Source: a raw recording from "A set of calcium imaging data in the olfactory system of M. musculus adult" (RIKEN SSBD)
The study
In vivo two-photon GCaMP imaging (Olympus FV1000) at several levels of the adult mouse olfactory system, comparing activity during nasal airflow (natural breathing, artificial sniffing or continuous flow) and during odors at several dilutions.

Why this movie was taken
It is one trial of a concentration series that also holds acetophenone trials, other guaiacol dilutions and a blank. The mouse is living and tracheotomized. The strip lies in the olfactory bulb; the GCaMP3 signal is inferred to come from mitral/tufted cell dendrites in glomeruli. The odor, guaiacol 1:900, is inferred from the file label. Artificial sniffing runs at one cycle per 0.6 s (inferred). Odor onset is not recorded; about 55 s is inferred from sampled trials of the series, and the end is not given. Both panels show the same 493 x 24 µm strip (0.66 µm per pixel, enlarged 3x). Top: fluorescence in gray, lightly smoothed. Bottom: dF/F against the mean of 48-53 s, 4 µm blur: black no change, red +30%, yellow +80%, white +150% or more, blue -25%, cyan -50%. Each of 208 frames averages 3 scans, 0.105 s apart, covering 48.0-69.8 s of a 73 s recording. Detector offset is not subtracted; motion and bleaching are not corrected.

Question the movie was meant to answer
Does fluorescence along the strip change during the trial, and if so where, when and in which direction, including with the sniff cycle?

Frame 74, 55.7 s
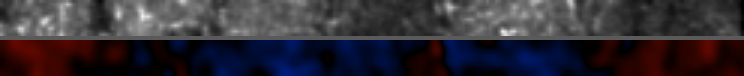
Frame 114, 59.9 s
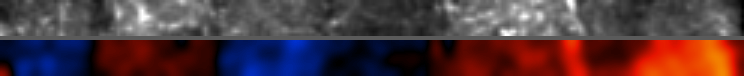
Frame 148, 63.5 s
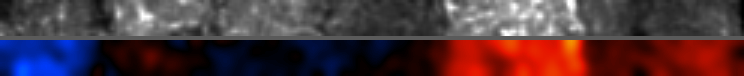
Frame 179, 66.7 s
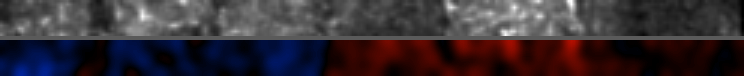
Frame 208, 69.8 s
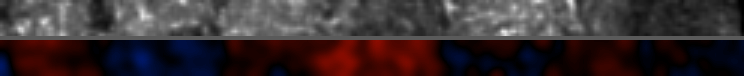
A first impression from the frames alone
A border process responds more strongly and longer than the glomerulus it bounds. From about 59.2 s this band stands out above the rest of the far glomerulus. It is the strongest part at 62.3–64.7 s and still clearly raised at 65.4–66.0 s, when most of the glomerulus is back near its mean. By 67.3 s it has almost merged with the rest. Before odor the same edge sometimes falls while the interior does not (54.2 and 54.8 s). The notes treat the glomerulus as one unit. The band could be the dendrite or soma of one external tufted or juxtaglomerular cell, or a sliver of another glomerulus with its own receptor. If it belongs to the same glomerulus, sister or local cells sharing one receptor input would differ in gain and duration. Caution: it lies on a bright, steep edge, so a small shift in depth or sideways could add to it.

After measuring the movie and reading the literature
One strand outresponds the glomerulus it borders
In one mouse, a bright strand at the edge of one odor-processing unit of the olfactory bulb brightened about 1.7 to 2.5 times as much as the rest of that unit in two of three guaiacol trials, but why it did so, and whether this is special to guaiacol, remains open.

What is missing comes first. Whether the band's gain depends on the odor could not be tested properly: there is one acetophenone trial, and only one of its sniff cycles, on a falling edge, overlaps the guaiacol response range. Cell identity and repeat trials are also unavailable.

A glomerulus collects input from sensory neurons sharing one receptor. If all dendrites there simply passed on that input, they would rise and fall together in proportion. The first reader saw a strand at the border that did not.

The stronger response is real. In guaiacol 1:900 the bright border process rises by 0.71 against 0.41 inside, and stands at 0.52 against 0.21 at 64-66 s, with tissue outside at 0.09. Shifts are at most 0.14 pixel, and a simulated shift gives only a few percent with opposite signs across the ridge. Subtracting the flanks keeps the effect. It is clear in two of three guaiacol trials, weak at 1:8100 where outer tissue does the same, and has no match in the blank.

The longer response is not secure. Half-decay is 4.6 s against 2.8 s in one trial, but the excess left after allowing for higher gain is 0.04-0.07, about the size of drift before odor and in the blank. The pre-odor dip was not established in other trials.

The band responds to acetophenone with the interior and is suppressed with it afterwards, which argues against a separate glomerulus. Its acetophenone excess is smaller: 1.30 times in dF/F, nil in absolute units. An odor-specific gain would explain this. So, mostly, would a single odor-independent curve with a 0.1 s lag, which fits all five trials with rms 0.078. That fit is flexible and in-sample and leaves misfits of up to 0.15, but it removes the need for an odor-specific gain. I therefore keep only this: a distinct element of the same glomerulus with its own input-output relation (about 55%, inferred), with a readout effect as main rival (about 25%). The band is not the only hot spot: 1-5% of interior pixels reach its ratio, though it exceeds all 32 overlapping interior strips of equal width.

Processing could contribute. Each frame averages three scans, which blurs fast differences but cannot make a spatial difference lasting seconds. Light smoothing mixes band and flanks, which would shrink the difference. The unsubtracted detector offset and out-of-focus haze scale dF/F differently in band and interior, and the strip is one plane, so depth change is not excluded.

The source paper was not available. The nearest opened paper shows that sister tufted cells of one glomerulus differ in timing and duration. What is left as new is one border process with a larger guaiacol response, in one mouse.

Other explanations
1. Same activity, different readout: indicator nonlinearity, less haze on a bright process, slower calcium (about 25%). For: the shared curve with lag; ratio falling with amplitude; sniff gain of only about 0.9 in absolute dF. Against: the curve bends oddly (steep to 0.5, shallow to 1.2, steep again); 1:8100 gives ratio 1.4 at interior 0.08 where 1:900 gives 2.4 at 0.11; post-acetophenone suppression gives only 1.35.
2. Spill from an adjoining glomerulus or haze (about 12%). For: neighbors respond strongly to guaiacol and the 1:8100 excess resembles outer tissue. Against: at 64-66 s in 1:900 outer is 0.09 and band 0.52; flank subtraction keeps it; adding neighbors raises R2 only from 0.89 to 0.90.
3. Sliver of another glomerulus (about 5%). Against: synchronous acetophenone response and shared suppression.
4. Motion or focus (about 3%). Against: shifts and predicted errors are small and the blank lacks it. Slow depth change is only indirectly limited.

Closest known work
Nearest: PMC6597857 (passages opened): sister superficial tufted cells of one glomerulus differ in latency, rise and duration under artificial inhalation, two-photon GCaMP6f. Same: unequal output within one glomerulus. Differs: identified somata, single inhalations. Left as new: only that a border process shows higher response size than the surrounding tuft in two guaiacol trials.
PMC5890244 (passages opened): sister mitral/tufted cells of the M72 glomerulus are diverse for most ligands and uniform for the strongest. Same: a possible parallel, if the odor difference were real. Differs: spikes, first sniff, awake mice.
PMC3578271 (passages opened): most odor-responsive juxtaglomerular neurons lie within 20 µm of their glomerulus border. Same: active elements at the border. Differs: dye-loaded somata.
PMC8059884 (passages opened): slow and prolonged glutamate drive; whole-glomerulus signals.
PMC6265328 (abstract only): functional microdomains in glomeruli, rare with one intact OMP copy; sensory-axon reporter.

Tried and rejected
Narrowed after checking: the claim that gain depends on the odor. It rested on absolute dF (1.00 for acetophenone); in dF/F, which corrects for the dimmer acetophenone trial, the ratio is 1.30, against 1.8-2.4 in 1:900 and 1:100. Amplitude matching at interior 0.45-0.75 gives 1.90 (10 cycles, 1:100) against 1.53 for acetophenone, but that is 1 cycle, on the falling edge, where lag inflates it.
Single multiplier: within 1:900 the dF ratio is 2.22, 1.46 and 2.05 in successive windows, but one slope plus a constant gives R2 0.89, and 0.92 in 1:100.
Clipping: excluding clipped pixels changes little. Motion rejected.
Interior ratio maps of 1:900 and 1:100 correlate at 0.80, inflated by a shared denominator. Ratios with tiny denominators (blank, 1:8100, late 1:900) were not used.

